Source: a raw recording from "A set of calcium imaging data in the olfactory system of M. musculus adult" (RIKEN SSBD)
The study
The collection uses in vivo two-photon GCaMP imaging at several levels of the mouse olfactory system to compare activity during nasal airflow (natural breathing, artificial sniffing or continuous flow) and during odors at several dilutions.

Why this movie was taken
It is one trial of a concentration series that also has amyl acetate and blank trials. Odor: ethyl hexanoate 1:8100 (from the file label). A living, tracheotomized adult mouse, olfactory bulb; the imaged structures are inferred to be mitral/tufted cell dendrites in glomeruli. Indicator GCaMP3 (brighter when calcium rises). Artificial sniffing, one cycle per 0.6 s (inferred). Both panels show the same 509 x 24 µm strip, 0.66 µm per pixel. Top: gray fluorescence, lightly smoothed. Bottom: dF/F against the mean of 48-53 s, blurred 4 µm: black no change, red +30%, yellow +80%, white +150% or more, blue -25%, cyan -50%. 207 frames, 0.106 s apart, each the mean of 3 scans, cover 48.0-69.8 s of a 73 s recording. Stimulus times are not recorded; odor onset near 55 s is inferred from other trials in the series. No motion or bleaching correction; detector offset not subtracted. The trial was not selected for its content and may be uneventful.

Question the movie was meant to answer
Does calcium fluorescence in this strip change during odor delivery or with the sniff cycle at this dilution, and if so where, when and in which direction?

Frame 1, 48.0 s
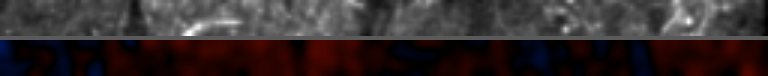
The strip probably crosses several glomeruli of the olfactory bulb, where sensory axons carrying the same odorant receptor converge on the apical dendrites of mitral and tufted cells. Glutamate from those axons depolarizes the dendrites and lets calcium in, which GCaMP3 reports as brighter fluorescence, while periglomerular and short-axon cells limit and spread the response through inhibition. The tracheotomy separates breathing from nasal airflow, so the artificial sniff, about every 0.6 s, sets when odor reaches the epithelium. Airflow alone may also drive the bulb, since many mouse sensory neurons are known to respond to mechanical pressure. The trial asks whether dilute ethyl hexanoate adds to that drive, and in which glomeruli.

The network is now at pre-odor rest. Fine-textured neuropil fills most of the strip, crossed by a bright curved process, probably a dendrite, with brighter compact profiles near the opposite end; the dark gaps may be vessels or borders between glomeruli. Calcium sits slightly above its baseline mean over broad stretches and slightly below it in small patches. Such weak deviations could be ongoing or sniff-locked activity, but also noise or slow drift, and one frame cannot reveal a rhythm.

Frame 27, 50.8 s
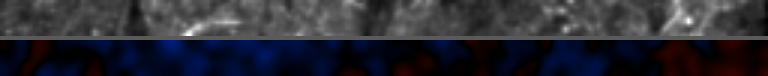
Before any odor is expected, the glomeruli already cycle about once per artificial sniff. Calcium in the broad territory around the curved process, roughly 150 µm wide, swings about 8% either side of its baseline mean, with highs near 48.5, 49.2, 49.7 and 50.3 s, 0.6 s apart. The far territory with the bright compact profiles contains weaker swings beside the last dark gap and stronger ones past it, about 10% either way. The tissue beyond the first dark gap swings weakly and nearly oppositely, low when the broad territory is high. Pixel noise would not move such wide areas together at a fixed interval, and opposite signs argue against a uniform brightness drift.

Each block may be one or two glomeruli whose mitral and tufted dendrites share receptor input, probably airflow-driven and differing in phase. Tissue pulsation at the same rate could still add to the swings. Every change is small and reverses within a cycle, with no sustained response.

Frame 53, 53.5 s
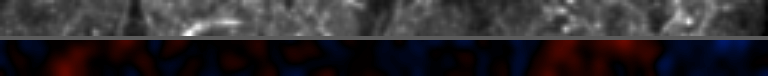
The glomerular territories keep cycling with the sniff before the expected odor, each with its own timing. Calcium in the broad territory peaks at about +9% near 51.0, 51.5, 52.1, 52.8 and 53.3 s and falls to about -8% between, so the interval stays at 0.6 s. The territory past the last dark gap swings slightly more, from about +10% to -10%, and runs about 0.06 s ahead. Its neighbour with compact profiles, about 80 µm wide, keeps nearly the broad territory's timing but swings only about 3%. The tissue beyond the first dark gap peaks about 0.2 s after the broad territory.

Within each territory the timing is nearly uniform, and it steps at the dark gaps. Borders at the gaps and widths typical of mouse glomeruli suggest distinct glomeruli. Airflow-driven receptor input arriving with glomerulus-specific latency is the simplest reading, though uneven tissue pulsation is not excluded. No territory holds its rise.

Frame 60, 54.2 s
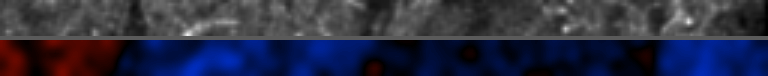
The broad glomerular territory around the curved process goes through one more sniff-length cycle, still before the expected odor. Its calcium signal is about -7% at 53.6-53.7 s, reaches about +6% by 53.9 s, weakens and is near -10% again by 54.2 s. That low-to-low interval of roughly 0.6 s matches the artificial sniff. The territory past the last gap runs ahead by up to one frame, already near +9% at 53.8 s and -9% by 54.1 s. The tissue beyond the first dark gap runs nearly opposite, low at 53.9 s and high by 54.1 s.

Rhythmic airflow exciting receptor axons, with timing that differs between glomeruli, could produce this order. The fall takes 0.2-0.3 s, brisk but possible for GCaMP3, which releases calcium at about 5 per second at body temperature, a half-time near 0.13 s (PMC4630588). Pulsation carrying tissue through the focal plane may still contribute, and the sniff itself is not recorded.

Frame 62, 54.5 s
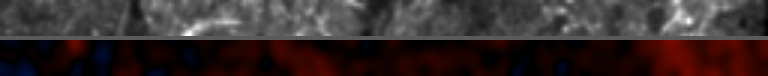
The glomerular territories begin the next upswing of the same sniff-length rhythm, still before the expected odor. The territory past the last dark gap leads: its calcium signal goes from clearly below baseline to slightly above it in one frame, about 0.1 s, and is the highest in the strip by 54.5 s. The broad territory around the curved process is still recovering at 54.4 s and only just passes its mean by 54.5 s. Meanwhile the tissue beyond the first gap falls back from its high to near baseline.

Staggered arrival of airflow-driven receptor input could explain this order, since glomeruli are known to differ in sniff latency. The opposite change beyond the first gap could also come from axial tissue pulsation, but the processes show no clear sideways shift and each territory changes as a unit up to its border, which suits glomerular input better.

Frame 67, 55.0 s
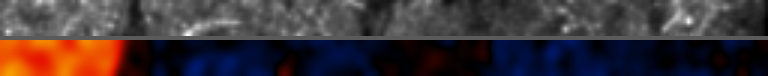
The glomerulus beyond the first dark gap has switched on strongly, most likely its first response to ethyl hexanoate. Its calcium signal is only slightly above baseline from 54.7 to 54.9 s, then reaches roughly +45% about 0.1 s later. The rise fills this territory, at least 80 µm wide, and stops sharply at the gap. Many dendrites responding together suggests a synchronous volley from sensory axons sharing one receptor, with glutamate opening routes for calcium entry. The same fine neuropil texture brightens in place, so pulsation is a poor explanation here, and the timing fits the inferred onset near 55 s.

The other territories peak weakly by 54.6 s, dip at 54.8-54.9 s and partly recover by 55.0 s. Their dip comes about 0.6 s after the last one, supporting the sniff-like rhythm, and it precedes the jump, so inhibition from the activated glomerulus did not cause it. One frame cannot show whether the response will persist.

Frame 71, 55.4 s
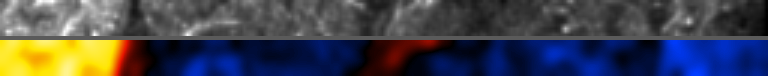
The glomerulus beyond the first dark gap gives its first sniff-sized odor response: calcium climbs to about +85% by 55.1 s, peaks near +105% at 55.2 s and slips back to about +87% by 55.4 s. The same fine dendritic texture brightens in place. Most of the rise takes about 0.3 s, as expected if a sniff delivers a brief receptor-axon volley, while slow GCaMP3 decay or continuing glutamate release holds the signal up.

A second, weaker response starts just beyond the second dark gap, at the far border of the broad territory. There an oblique process, probably dendritic, lights up from 55.1-55.2 s to about +10-20%.

The territory past the last gap moves the other way, from near baseline at 55.1 s to roughly -17% by 55.4 s, with a sharp edge at the gap. It follows the jump by 0.2-0.3 s, so inhibition through periglomerular or short-axon cells is possible, as is a loss of its own receptor input. However, the broad territory also dips again about 0.6 s after its last low, so part of this fall may be the sniff-like trough.

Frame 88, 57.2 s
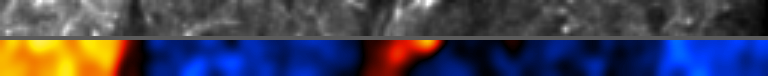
The glomerulus beyond the first dark gap keeps responding to successive sniffs while its response begins to wane. Its calcium peaks at about +125% at 55.7 s, then at lower maxima near 56.3 and 56.9 s, with troughs between them that sink to roughly +70% by 57.2 s. The 0.6 s spacing fits renewed receptor-axon input with each sniff, and adaptation or presynaptic inhibition probably lowers the envelope. Its peaks now slightly precede the broad territory's, whereas before odor they trailed by 0.2 s, so odor has reset its timing within the sniff.

The oblique process builds instead, over several sniffs. Its core rises to about +45% at 55.8 s and +50% at 56.5 and 57.0 s, with troughs near +30%, and its brightest end reaches +75-90%. These peaks come about 0.1 s after the responder's, so its receptor input probably arrives later and recruits more slowly.

The territory past the last gap stays about 10-23% below baseline across several cycles, and the broad territory sinks to about -4 to -14%. Such persistence is more than a passing trough. Lateral inhibition is one explanation; weaker receptor input is another, because suppressed mitral/tufted calcium is often matched by less glutamate (PMC8059884).

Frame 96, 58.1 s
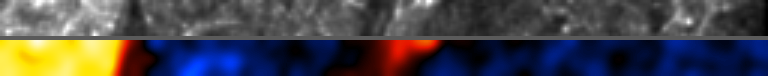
The responsive glomerulus follows each sniff on a declining base: calcium peaks near +95% at 57.5 s and again at 58.1 s, with a trough near +60% between them, lower than the last. The two peaks are similar, so waning is now clearer between volleys than at their height. Probably each sniff still recruits receptor axons, at a level set by adaptation and presynaptic inhibition, while GCaMP3 decay partly fills the troughs.

The territory past the last gap stays suppressed but still ripples with the sniff. It lightens to about -11% at 57.4 s, sinks to -22% by 57.9 s and returns to about -8% at 58.1 s. This is a shallow high within one cycle, not yet an escape, and its swing is about half its pre-odor size, as if airflow reaches these dendrites with less effect.

Suppression is deepest near the curved process, where patches stay around -25%. The oblique process remains sniff-paced, but its peaks fall to about +40% by 58.2 s and its brightest end from almost +90% at 57.0 s to about +65%, suggesting its drive is declining.

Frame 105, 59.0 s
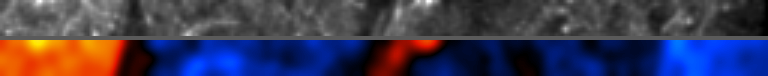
The responsive glomerulus is still paced by the sniff, but its envelope is sagging: calcium falls to about +60% at 58.4 s, recovers to only about +83% by 58.7 s and drops to roughly +50% by 59.0 s. Receptor adaptation or growing presynaptic inhibition probably weakens each volley.

The territory past the last gap remains suppressed at a steady level. Its highs are near -11% and its lows near -20 to -23%, much as a second earlier, although the responder has weakened. Suppression therefore does not simply track that glomerulus; slow inhibition, input from glomeruli outside the strip or reduced receptor drive could hold it. The territory with compact profiles is suppressed too, but only by about 5-8% and with hardly any ripple, so the effect differs between glomeruli and is not uniform dimming.

The shared troughs fall within 0.2-0.3 s, which fading calcium between sniffs can produce; pulsation may add to them. The oblique process also keeps the sniff rhythm, between about +20% and +40%.

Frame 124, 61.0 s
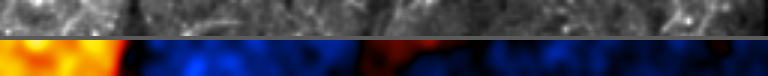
The responsive glomerulus still follows each sniff on a slowly falling envelope, while the territory past the last gap shows its first hint of recovery. The responder's calcium swings between about +77% and +43-47% through 60.5 s, then peaks lower, at about +65%, by 61.0 s. Adapted receptor axons probably still fire with every sniff.

The highs of the territory past the last gap are about -12% at 59.2 s, -10% at 59.9 s, -9% at 60.5 s and -3% at 61.0 s, whereas its lows stay near -21%. Only the last cycle is clearly higher, so release is just beginning. It comes as the responder weakens, but the broad territory stays suppressed at about -8 to -17%, with patches near the curved process around -25%, so no single source of inhibition explains both.

The oblique process declines steadily: its sniff peaks fall from about +30% at 59.4 s to +24% at 60.6 s, and its brightest end is near +20% by 61.0 s, probably as its receptor input fades.

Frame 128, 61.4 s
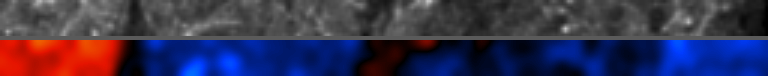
The responsive glomerulus drops to its lowest level since its response began, probably because the drive from its receptor axons is faltering. After a modest high near +68% at 61.1 s, its calcium signal falls to about +30% by 61.4 s, throughout the territory and below the earlier troughs of roughly +43-49%. A weaker volley, further adaptation or the end of odor delivery could each let calcium clear; the next sniff should show whether input returns.

The territory past the last gap falls at the same time, from about -3% to -18%, ending sharply at the gap. This is its regular sniff trough and is only slightly shallower than before, so its recovery has not outlasted the cycle. The broad territory briefly lightens to about -5% at 61.1-61.2 s, then sinks to -13%. The compact profiles' territory changes little and stays about 8% below baseline.

The oblique process is nearly silent, with its core at about +5% and its brightest end near +15%, so the two odor-driven structures are failing together.

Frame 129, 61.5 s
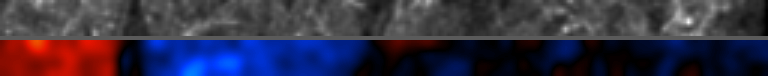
The airflow-like rhythm continues at the far end of the strip while the responsive glomerulus gets no visible new drive. The territory past the last gap rebounds from about -18% to near baseline within one frame, about 0.1 s, and its dendritic texture brightens in place. A fresh volley from airflow-sensitive receptor axons, or brief release from inhibition, could lift calcium this quickly. Here, as at 54.5 s, it leads the upswing. The neighbour with compact profiles also returns close to baseline, after several seconds held below it.

The responder instead slips further, to roughly +22%, and the broad territory falls to about -17%, with deeper patches near the curved process. This divergence makes one shared movement a weaker explanation for the 61.4 s drop, although uneven axial pulsation could still contribute. The responder may simply be later in the cycle, or its odor input may be ending; one frame cannot separate these. The oblique process fades to about +5%, its brightest end to +10%, consistent with declining odor drive.

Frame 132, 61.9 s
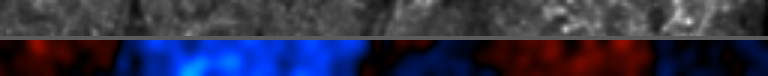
The responsive glomerulus has probably lost its odor drive: its calcium falls steadily from about +22% to +10-15% at 61.7 s and to roughly +5% by 61.9 s, across the whole territory. A sniff-timed peak was due near 61.7 s, 0.6 s after the last one, and none appears, so a later phase in the same cycle is now unlikely. With little fresh glutamate from receptor axons, the signal clears with a half-time of about 0.2 s, a pace GCaMP3 can report. The oblique process also nears baseline, consistent with the end of odor delivery.

Airflow input probably continues, because the territory past the last gap rises to about +5% at 61.7-61.8 s, then dips just below baseline. Its neighbour with compact profiles overshoots to about +10%, a swing of almost 20% from its odor-time level and perhaps a release from inhibition.

The broad territory instead deepens to about -20 to -22%, lower in patches near the curved process. Its suppression outlasts the responder's activity, so slow inhibition, other glomeruli or lost tonic drive may sustain it.

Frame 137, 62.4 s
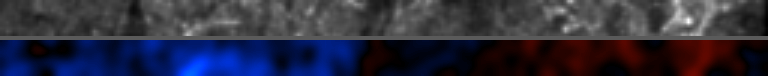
The odor response has ended, and the glomeruli that fell during it are regaining their airflow drive. The territory past the last gap stays near -8% until 62.1 s, jumps above baseline in one frame and reaches about +11% by 62.3 s, its highest level since odor onset and equal to its pre-odor highs. About 0.6 s separates this peak from the last, so the same sniff volley probably now meets less inhibition, or finds its receptor input restored.

The broad territory follows about one frame later, as at 54.5 s: it reaches its deepest level, about -24%, at 62.0-62.1 s, then recovers to roughly -12%, except near the curved process. Its suppression therefore outlasted the responder's activity by a few tenths of a second before starting to ease, consistent with slow inhibition.

The responsive glomerulus passes baseline and settles around -6%, without a sniff peak. Receptor adaptation or lingering presynaptic inhibition may be muting even its airflow input.

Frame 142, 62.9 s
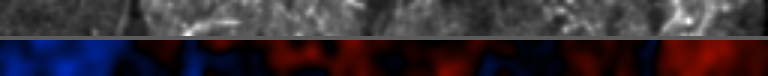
The glomeruli suppressed during the odor response regain their airflow drive, one after the other within the sniff. The territory past the last gap falls to about -8% at 62.6 s, then climbs to roughly +13% by 62.8 s and holds near it; this high comes about 0.6 s after the last. The broad territory sinks again to about -19% until 62.7 s, so its easing at 62.4 s was only one cycle's high. It then rebounds in two frames to slightly above baseline, highest toward the second dark gap, its first clear escape since odor onset. This jump of about 20% in 0.2 s is larger than its pre-odor swings. Inhibition has probably faded enough, or receptor input has returned enough, for one volley to excite these dendrites fully.

The responsive glomerulus stays near -10%, without joining the upswing. Before odor it often swung opposite to the broad territory, but it shows little rhythm now, which favours lingering adaptation or presynaptic inhibition.

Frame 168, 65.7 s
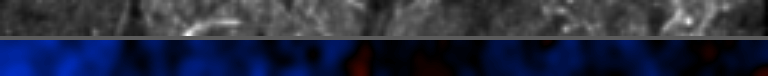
The suppressed glomeruli have regained their full sniff-paced drive, while the odor responder stays depressed. Calcium in the broad territory peaks every 0.6 s, with highs that grow from about +8% at 63.6 s to +13% at 64.7 s and +12% at 65.4 s. Its lows rise from about -9% to -3% before dipping to -5% again, so its mean sits slightly above its pre-odor level and its swing is as large as before odor. The territory past the last gap cycles between about +11% and -9% and peaks about 0.1 s earlier. A short bright process inside the broad territory, at the edge of the second dark gap, briefly reaches about +35% at 64.7 s, probably the same airflow volley at its brightest. The oblique process across that gap stays within a few percent of baseline, so nothing suggests renewed odor drive.

The responder remains near -10 to -13% nearly 4 s after its collapse, with only a faint ripple. Its neighbours are back at baseline, so strip-wide bleaching is unlikely; adaptation or lingering presynaptic inhibition is plausible, and local focal drift is not excluded.

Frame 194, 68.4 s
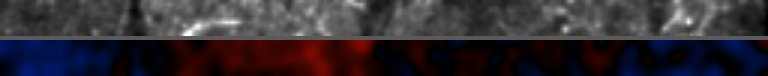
The network is back in a sniff-paced, airflow-like state with no further odor response, and only the former responder remains depressed. The broad territory peaks every 0.6 s, at about +12-14% near 65.9 and 66.5 s and about +9-11% from 67.1 to 68.3 s, with lows of only -3 to -6% between. The earlier suppression has gone.

The territory past the last gap swings between about +8% and -10% and leads the broad one by about 0.1 s in each cycle, the same order as at 54.5 and 62.4 s but a wider gap than the 0.06 s before odor. Receptor-axon input probably sets this order, and the broad glomerulus may still be responding slightly late after its suppression.

The responder stays near -7 to -12%, with a ripple about half its pre-odor size, more than 6 s after its collapse. Its neighbours cycle around baseline, so general bleaching does not explain this; lasting adaptation or presynaptic inhibition does, although slow local focal drift could add to it.

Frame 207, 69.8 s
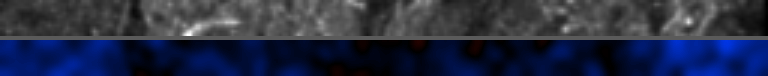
The glomeruli end the trial in a sniff-paced state, each keeping its place in the cycle. The territory past the last gap reaches lows near 68.5, 69.2 and 69.8 s, and the broad one follows about 0.1 s later, so the strip-wide dip now is a trough rather than new suppression. The territory past the last gap leads the rise too: it reaches about +8% at 69.4 s while the broad territory is at baseline, and is back near its mean soon after the broad one peaks around +9% at 69.5 s. Glomerulus-specific latency of airflow-driven receptor input probably sets this order.

Both territories lose up to about 17% within 0.3 s, a pace that calcium clearance reported by GCaMP3 can approach, so pulsation is possible but not required.

The former responder stays near -6 to -12%, with little ripple, eight seconds after its collapse. In a blank trial of this series the same glomerulus holds its baseline and its ripple to the end, so the depression is probably an after-effect of its odor response, such as adaptation or presynaptic inhibition, rather than bleaching.

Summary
In olfactory glomeruli, receptor axons sharing one receptor type release glutamate onto mitral and tufted dendrites, and local interneurons limit and spread the response. GCaMP3 reports the resulting calcium. Before odor (48.0-54.9 s), each territory swung every 0.6 s, by about 3-10%, with its own phase, probably paced by airflow. At 55.0 s the glomerulus beyond the first dark gap switched on, reached about +125% by 55.7 s, then waned while peaking with successive sniffs. An oblique process, probably dendritic, built up over three sniffs to about +50%, its brightest end near +90%, also sniff-paced. The broad territory and the one past the last gap fell to about -10% and -15% on average, the compact-profile territory to -7%, and their sniff swings roughly halved or more. The responder faltered from about 61.1 s and crossed baseline near 62.0 s, probably as odor input ended. Compact profiles rebounded at 61.8 s; the other territories regained full swings between 62.3 and 62.9 s and kept them to 69.8 s, while the former responder stayed near -10%.

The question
Yes, on both counts. In the expected odor window one glomerulus and the oblique process rise (55.0-61.4 s), while other territories fall. A blank trial of the same strip shows neither change: the responder's territory stays within about 2% of baseline. The same glomerulus also responds to stronger ethyl hexanoate (1:300 and 1:100) but hardly to amyl acetate 1:2700, so odor is the likely cause, although stimulus times are unrecorded. Fluorescence also cycles every 0.60 s throughout, and the blank shows the same rhythm and order, so odor is not needed for it. Odor resets the responder's timing, from about 0.2 s after the broad territory to slightly before it, and weakens the rhythm where calcium falls. Lateral tissue shifts are too small to explain the cycles, and timing steps sharply at glomerular borders, which favours airflow-driven activity; axial pulsation may still add, and the sniff is not recorded. Uncorrected offset probably makes percentages too small.

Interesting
1. The territory past the last gap leads the broad one by about 0.06 s before odor and about 0.1 s after it. The broad territory becomes later, by roughly 40 ms, while the far one keeps its phase; the blank shows no such shift. Odor may leave a lasting delay in that glomerulus's airflow response. Confidence is moderate, from one trial. Recording the sniff, stopping airflow and imaging a calcium-insensitive reference would test it.

2. Suppression is uneven: about 15% past the last gap, 10% in the broad territory until 62.8 s, after the responder has returned to baseline, and 7% at the compact profiles, which then overshoot. Selective, slow inhibition is one explanation. Weaker receptor input is another, since suppressed mitral/tufted calcium is often accompanied by suppressed glutamate (PMC8059884). I am confident in the pattern, less in the mechanism. Glutamate imaging, with local GABA receptor block or short-axon cell silencing, would separate them.

3. The former responder stays about 10% low, with its ripple about halved, for about 8 s after its collapse. The blank shows no such decline, and the same glomerulus undershoots similarly after ethyl hexanoate 1:300, so bleaching or drift is unlikely. Receptor adaptation or presynaptic inhibition could mute its airflow input. Confidence is moderate. Longer recovery and imaging of receptor-axon terminals would help separate these.

